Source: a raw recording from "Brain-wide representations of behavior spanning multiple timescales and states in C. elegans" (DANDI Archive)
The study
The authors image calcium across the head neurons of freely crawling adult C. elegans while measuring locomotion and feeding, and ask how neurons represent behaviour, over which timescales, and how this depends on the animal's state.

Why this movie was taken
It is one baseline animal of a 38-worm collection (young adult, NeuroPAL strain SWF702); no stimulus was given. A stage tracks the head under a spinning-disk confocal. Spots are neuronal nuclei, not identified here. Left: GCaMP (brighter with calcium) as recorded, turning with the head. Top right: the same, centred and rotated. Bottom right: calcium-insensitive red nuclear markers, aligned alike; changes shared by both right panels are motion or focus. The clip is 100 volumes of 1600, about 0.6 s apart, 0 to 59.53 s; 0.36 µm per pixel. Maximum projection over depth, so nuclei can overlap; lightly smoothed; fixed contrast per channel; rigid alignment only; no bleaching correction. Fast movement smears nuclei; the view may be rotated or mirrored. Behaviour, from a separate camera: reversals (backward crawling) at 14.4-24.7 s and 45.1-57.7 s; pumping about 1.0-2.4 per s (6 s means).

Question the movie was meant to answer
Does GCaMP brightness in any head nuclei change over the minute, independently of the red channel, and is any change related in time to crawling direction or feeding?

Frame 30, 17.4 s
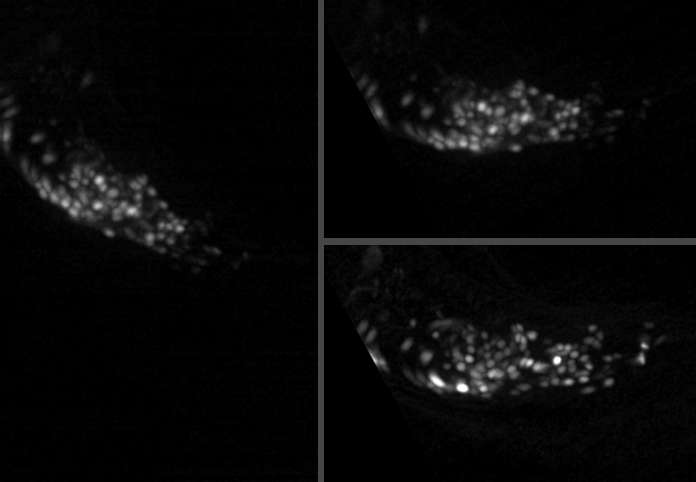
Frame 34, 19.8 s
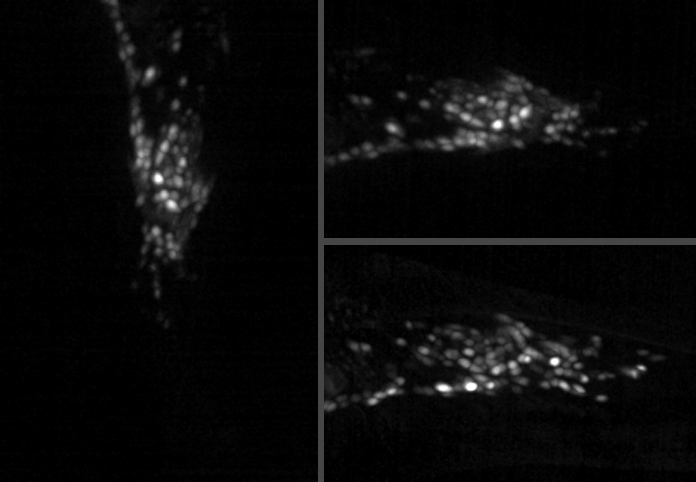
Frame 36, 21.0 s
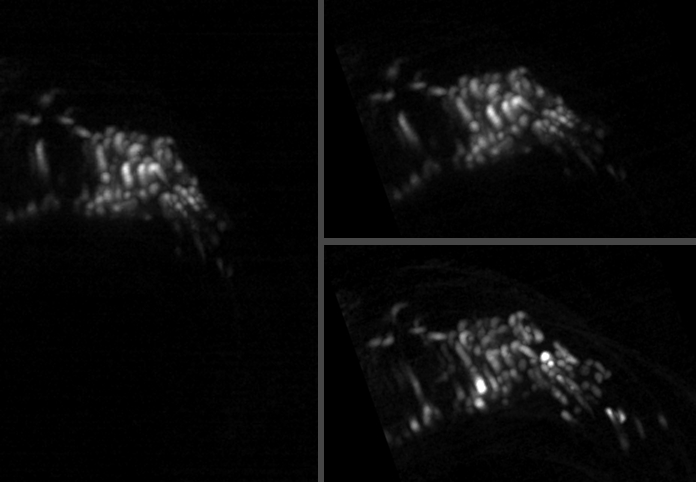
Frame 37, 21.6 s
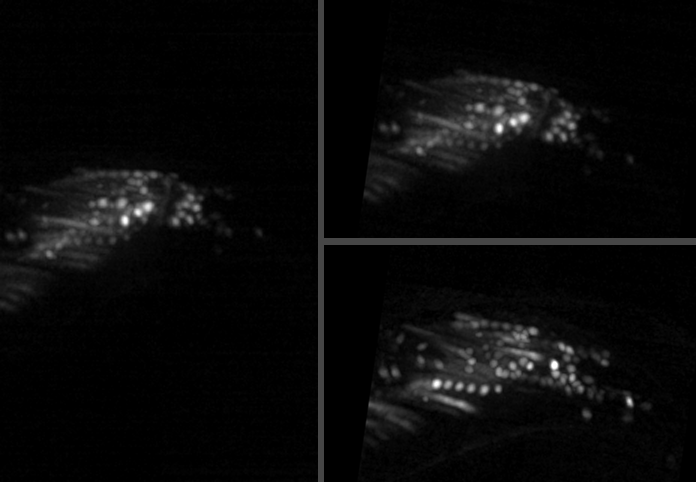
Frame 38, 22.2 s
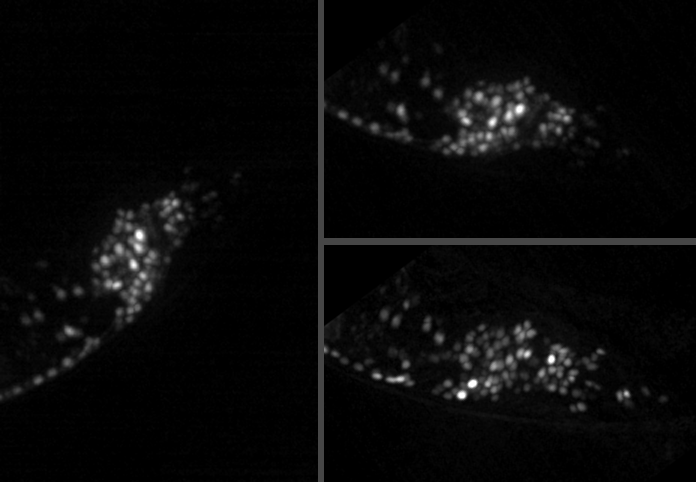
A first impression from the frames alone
Two neighbouring forward-related neurons separate during both reversals. Seen: both nuclei are bright outside reversals. In the first reversal the noseward one loses about half its GCaMP within 3 s and its partner about a fifth. In the second the noseward one falls to about a third of its earlier level while the partner stays moderate. Red changes less. Inference: they are probably different cell classes, or differently driven members of one class, one gated strongly by direction and the other more tonic. Repetition makes chance overlap less likely, but it is still only two events.

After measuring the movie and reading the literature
Two neighbouring forward-active neurons fade by different amounts
In one crawling worm, two adjacent brain cells that glow with activity during forward movement both faded in the two reversals filmed, the one nearer the nose faster and further; a similar pair did the same in one other worm, while in a third the movement control did not support it.

What could not be tested comes first: the two cells are not identified, depth is collapsed, and only one minute was available. A shift test of the N/P ratio against reversal times is not significant (8 of 100 shifts do as well with lag allowed). Cause and mechanism are therefore open.

What is seen is simple. Two adjacent nuclei at the rear of the head ganglia, away from the nerve cord, are bright while this worm moves forward. In 2 of 2 reversals the noseward one (N) fades faster and further than its partner (P). In the first, N lost 51% in 3 s and P 19%. In the second, N fell from the display limit to 246 and P from about 930 to 632. The forward peaks are clipped, so the falls are lower limits.

The red channel weakens the result without removing it. Red at N fell to 0.61-0.93 of its start, depending on reversal and method, while green fell to 0.40 and 0.34. Neighbouring nuclei stayed constant.

P is not tonic, as the first reader suggested. It sinks slowly, stays low after the first reversal, and needs over ten seconds of forward motion to recover. N is also still low for about 3 s after that reversal ends. Both cells are thus forward-related, and they differ in speed or depth.

Of five other worms, one repeats this with the control passed: rec_16049364, 2 of 2 reversals measured, noseward green at 0.26 and 0.37 against red at 0.64 or more. In rec_16049365 the green split appears in 2 of 3 reversals, but red at the noseward cell falls as much in all 3, so movement or depth could explain it there. Three worms could not be scored. The supported claim is therefore 4 of 4 reversals in 2 worms, against 0 of 3 in a third.

A depth projection could place left and right members of one class side by side, or hide a neighbour; rigid alignment without 3D tracking could let a depth shift dim N alone. These are the main rivals. No averaging over animals was used, and the one-minute excerpt limits the number of events.

The result is of a known kind. The nearest paper I opened, from the same laboratory and strain, reports that forward-active neurons have different timescales and dynamics (PMC11326294), and the dataset's title names multiple timescales. The source paper could not be opened. What is left as new is small: one unidentified neighbouring pair, which the archive's labelled traces could name.

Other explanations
1. Left and right members of one class, seen side by side in projection, differently driven or loaded: about 30%. For: overlap in projection, same sign. Against: same ordering and red difference in three worms, though shared mounting side could give that.
2. Motion, focus or depth change at N as main cause: about 15% here. For: red at N falls to 0.61-0.93 (fit 0.61-0.66), red correlates with green (r 0.59), and in rec_16049365 red falls as much as green. Against: here and in rec_16049364 green falls clearly more; neighbours and P's red do not follow.
3. Green light leaking into red, which would make the red control too strict: possible but not consistent. Red-on-green slope at the noseward cell is 0.07 here, -0.03 in rec_16049364, 0.21 in rec_16049365. It cannot rescue rec_16049365 without a separate test.
4. Projection overlap, with another cell over N or P: less than 10% as cause of the split; two-peak fits with background give a larger N fall, but depth is not available.
5. Higher resting brightness of P rather than slower dynamics: about 25%, overlapping the main account. P's late recovery favours slower dynamics, from one event.
6. Display saturation: clips the forward peak and understates the fall; not the cause. Bleaching: excluded, both recover.
7. Pumping: untested.

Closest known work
Nearest, opened: PMC11326294, Kramer et al. preprint, same laboratory and strain SWF702. AVB, RIB and RID activate at forward onset and stay high in runs; a large set of other forward-active neurons has different timescales and dynamics (Fig. 4 caption: varied dynamics). Same: forward-active cells that differ in kinetics. Differs: identified cells, averages of 175-762 runs, aligned to run start and across runs. Left as new: only that two unidentified adjacent cells differ in how far and fast they fall in reversals, in two worms.
PMC8439659 (opened): neurons with diverse velocity tuning, AVA identified; no adjacent pair compared.
PMC9882198 (opened): same strain, encoding model; about serotonin and food.
PMC13277833 (opened): ADA, AVH, PVQ integrate aversive stimuli; not direction.
PMC8139836 (AIY motor state; opening only) and PMC13246447 (journal version of Kramer; opening only): not opened.

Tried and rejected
Duplicate frames: none. Panel offset about 1 px, used for red. Red re-measured three ways after review (fixed disc, local-maximum disc, two-peak fit), which showed that rec_16049365 fails the control; my first version had counted it as a repeat. Lag-aware shift test run: not significant. My earlier statement that N/P was at least 0.88 in every forward frame was wrong; 4 of 54 are lower, just after reversal 1. Late neighbour medians (frames 88, 90) are inflated by clipped reversal-active nuclei and not used. Reversals not measured: 2 of 4 in rec_16049364 and 2 of 5 in rec_16049365. Identity was not attempted.

